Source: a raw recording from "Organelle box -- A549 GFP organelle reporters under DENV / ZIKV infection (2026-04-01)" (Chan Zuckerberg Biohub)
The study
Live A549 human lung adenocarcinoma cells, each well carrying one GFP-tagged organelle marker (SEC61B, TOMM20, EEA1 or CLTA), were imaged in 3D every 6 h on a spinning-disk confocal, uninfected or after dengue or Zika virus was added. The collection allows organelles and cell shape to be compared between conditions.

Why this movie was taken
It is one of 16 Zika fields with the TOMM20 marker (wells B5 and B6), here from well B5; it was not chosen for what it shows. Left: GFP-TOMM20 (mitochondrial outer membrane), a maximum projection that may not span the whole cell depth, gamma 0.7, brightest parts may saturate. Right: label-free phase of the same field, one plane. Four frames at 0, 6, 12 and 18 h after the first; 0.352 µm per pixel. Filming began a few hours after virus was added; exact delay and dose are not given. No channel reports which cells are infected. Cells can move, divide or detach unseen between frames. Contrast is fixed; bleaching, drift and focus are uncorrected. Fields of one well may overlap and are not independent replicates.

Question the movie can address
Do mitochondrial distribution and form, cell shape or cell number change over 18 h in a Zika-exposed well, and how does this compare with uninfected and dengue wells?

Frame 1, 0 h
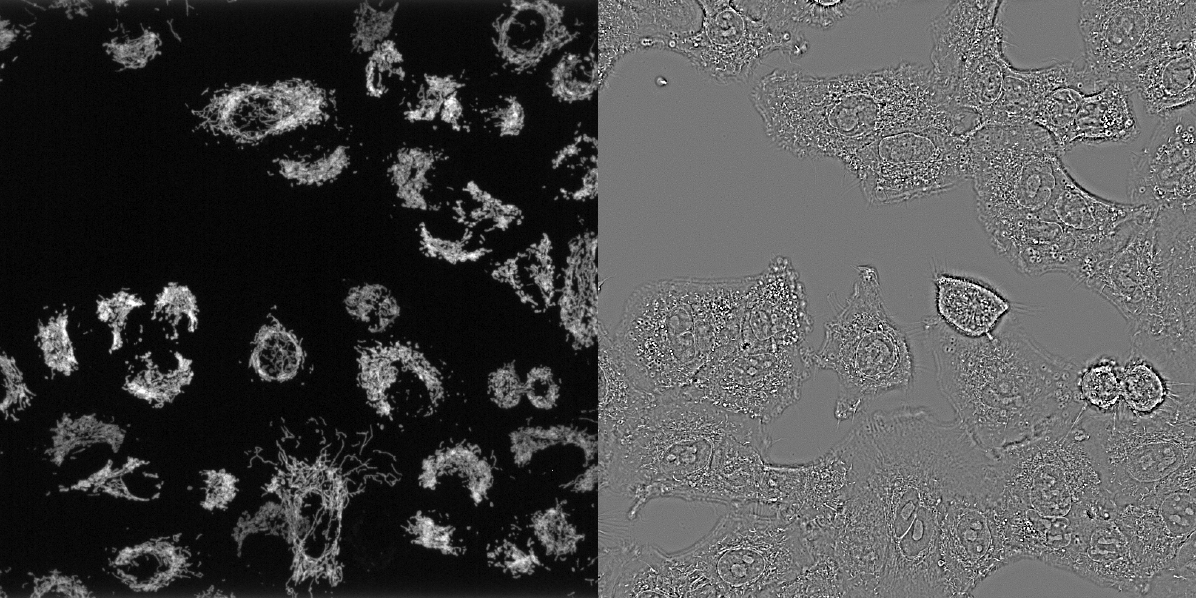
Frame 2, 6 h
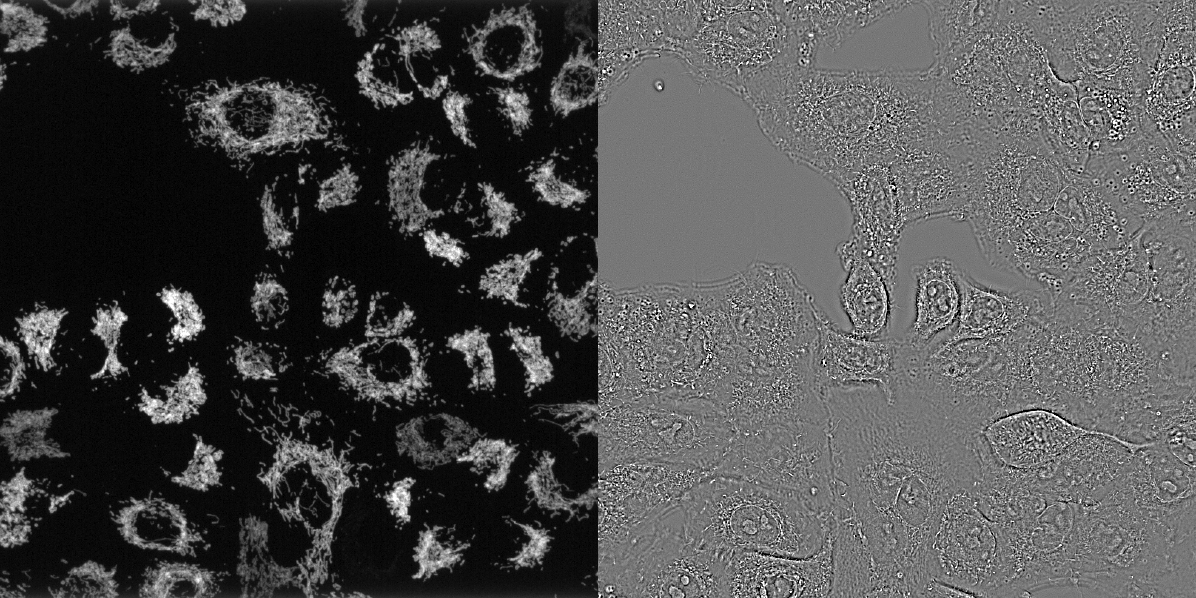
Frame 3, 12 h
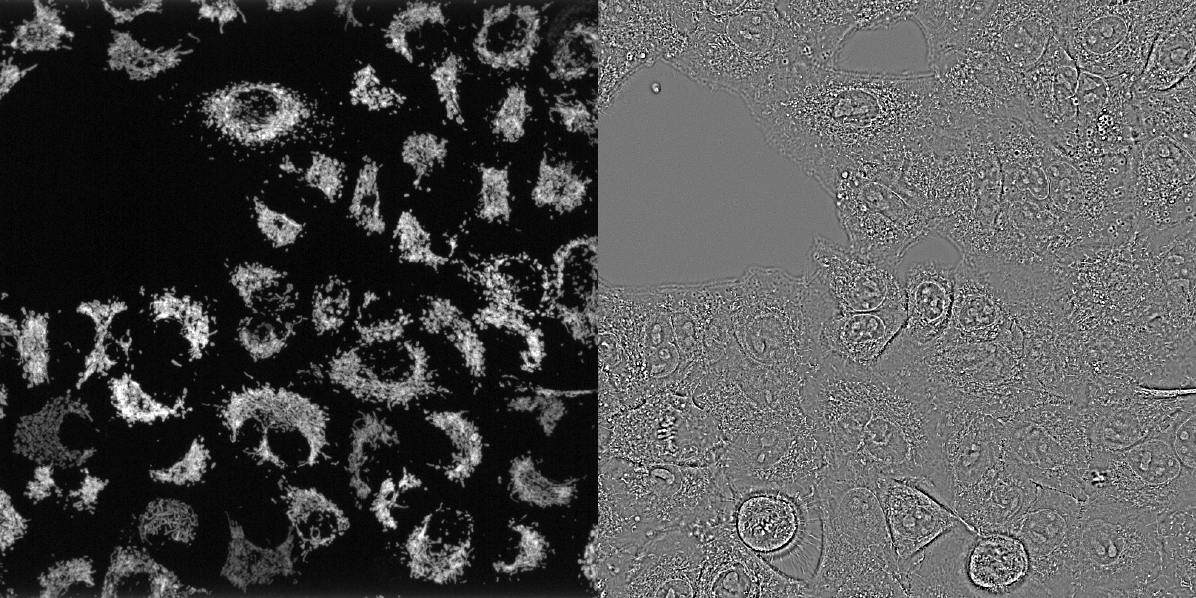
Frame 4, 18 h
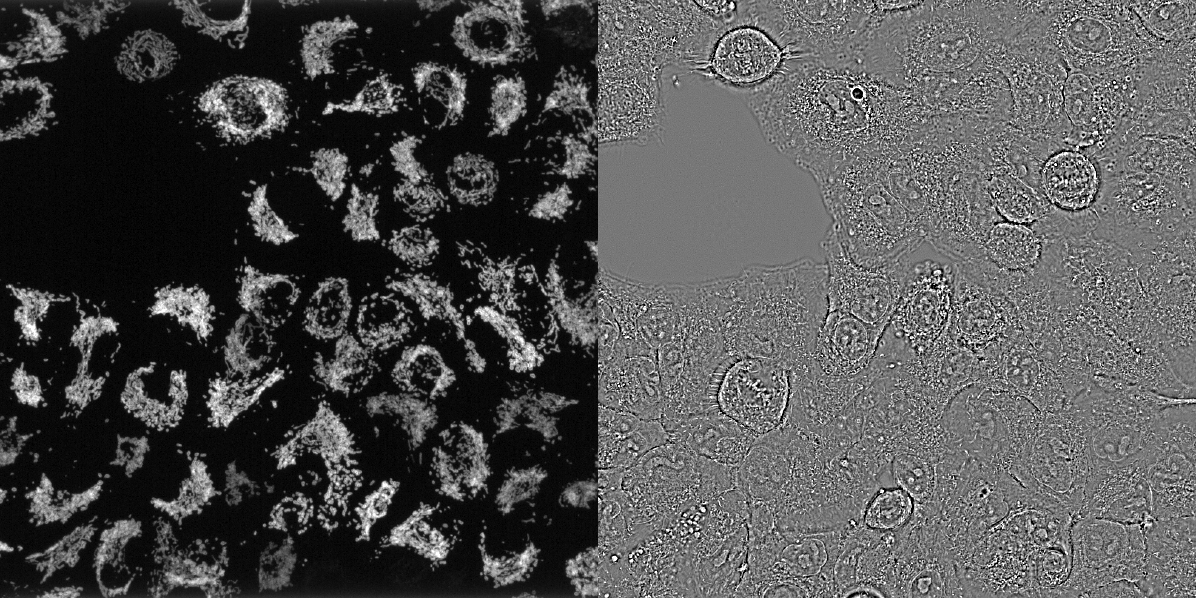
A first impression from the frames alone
Probable sister cells share separate, short, thick mitochondria for at least 12 h, and one becomes the vesicle-rich cell. Frames: the compact cell at 0 h holds a curved, tubular TOMM20 network. By 6 h two small neighbours stand in its place, both with sparse, well-separated thick rods. Both cells keep discrete rods and ovals at 12 and 18 h, scattered around and over the nucleus rather than packed into a crescent. The TOMM20 and phase panels align so that the vesicle-rich cell at 18 h is one of this pair. The pair beside them, probably from the cage-ringed cell, shows thinner, more tubular mitochondria at 6 h. Knowledge: mitotic fission is normally reversed soon after division. Inference: a state lasting two further frames in both sisters suggests an inherited setting (fusion defect, swelling, stress, or infection of the mother) rather than unfinished recovery from mitosis. The vesicles in one sister may be a later stage of the same state. The link between the two features has not been described in the notes.

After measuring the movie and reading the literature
Neighbouring cells with short, well-separated mitochondria in Zika well
Two touching cells, probably from one mother, keep unusually separated mitochondria for 12 hours, but the mitochondria are mostly no thicker than usual and cells like these are just as common in the one virus-free field examined.

What could not be tested comes first: sisterhood was not filmed, no channel shows infection, and without z-stacks we cannot tell whether the rods are truly disconnected. Any cause, such as a fusion defect, swelling or infection of the mother, is therefore untested.

At 0 h a compact A549 cell with a curved mitochondrial network sits at the central gap. From 6 h two small touching cells occupy the place until 18 h, when the left one carries bright vesicles. The first reader rightly saw well-separated mitochondria: 6 of 6 cell-frames lie in the top 14% of 572 cell-frames by a combined score, and automatic outlines agree in the 5 that could be matched. 'Thick' fails in 5 of 6: median width is 1.32-1.41 µm against a field median of 1.36-1.41 µm, and a one-pixel blur was easily detected. Only the left cell at 18 h is wide. The neighbouring pair is thinner, which makes this one look thick. The sisters are alike in width and object size, but their fragment density diverges from the 32nd to the 86th percentile of pairwise differences, and the left cell ends mostly as a ring.

The state is not particular to Zika. With a width filter that removes thin tubules, 13 of 80 uninfected cell-frames qualify, against 10 of 110 here, 19 of 198 in two other Zika fields and 21 of 184 in dengue. Close pairs with both cells high are 4 of 37 uninfected and 6 of 69 here. The score also persists over 6 h in the uninfected field (r 0.6 over 24 rough links), so lasting differences between cells are normal. One uninfected cell is high in 4 of 4 frames.

Measurements against this reading: that cell's neighbour is ordinary at 0 and 6 h (73rd, 30th percentile), so no clean uninfected twin pair was found; only 2 of 5 high uninfected links stay high, against 4 of 7 here; only one uninfected field has GFP; and unfiltered high scorers include thin networks.

The vesicle link rests on one cell. The more separated sister at 18 h has none, though the vesicle cell is also at its widest then.

Projection could contribute: it merges mitochondria in tall or crowded cells and leaves rods over the nucleus looking apart. I favour ordinary, persistent variation between cells (0.75). Nearest known is PMC7785723, opened, which shows real Zika shortening in neural cells. The record reports nothing on this.

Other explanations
1. Inherited low-fusion setting, with or without infection of the mother (about 0.10). For: both cells high for 3 of 3 frames; no clean uninfected twin pair found. Against: no infection label, no excess in 3 Zika fields, 5 of 6 cell-frames of ordinary width, diverging fragment density.
2. Delayed recovery from mitotic fission (about 0.05). For: probably recent division. Against: still present at 12 and 18 h; the 0 h cell has a curved network and is not clearly mitotic.
3. Optical effect: cell height and projection depth merge mitochondria in some cells and resolve them in others (about 0.10 as the main cause; likely contributory). For: maximum projection, crescents merge everywhere. Against: neighbours in the same frame differ. Cannot be excluded without z-stacks.
4. Vesicles as a later stage of the same state (sub-claim, about 0.05, independent of the above). Against: R, more separated at 18 h, has 0 bright phase peaks against 6 in L, and L lost fragment density as its vesicles appeared. For: L's mitochondria are widest when vesicles are present (1.58 µm). One cell only; the peak counter also gives 4 in a vesicle-poor neighbour, and the texture index did not pick out L, so neither is a strong test.

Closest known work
Nearest, opened (passages): PMC7785723, Zika for 24 h gives short rods and swollen puncta and low MFN2 in neural stem cells and SNB-19 cells, graded with viral protein. Same: short separate mitochondria after Zika exposure. Differs: other cells, fixed stains, infection marked per cell, real shortening against controls; here no excess over the uninfected field.
PMC5785974 (opened, passages): most HeLa sister cells share fate and time of death. Same: sister resemblance. Differs: death, not mitochondrial shape.
PMC4538849 (opened, passages): mitochondria fragment in mitosis and are spread in daughters by Miro/Cenp-F. Differs: no lasting short rods.
PMC4441460, PMC3954829 (abstracts only): form changes with cell cycle. PMC9555206 (abstract only): Zika-induced vacuoles in neural progenitors.
Left as new: only the unproven idea that sisters keep a shared separated-rod state for 12 h.

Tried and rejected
First segmentation (merged cells) and blobness/ridge measures did not separate visibly different cells. Skeleton counts break dim tubules: the periphery of the long-network cell scores as fragmented, and several top uninfected scorers are thin networks; a width filter was therefore added and the conclusion held. Phase-texture index failed to pick out the vesicle cell, so its null correlation is not used; the peak counter is rough. Phase drift estimates were inconsistent; GFP shifts were 5 px or less. Saturated pixels about 0.1% or fewer. Sister against neighbour similarity over many proven sister pairs could not be tested: divisions are not filmed at 6 h spacing. Z-stacks, infection stain, OPA1 and DRP1 unavailable.

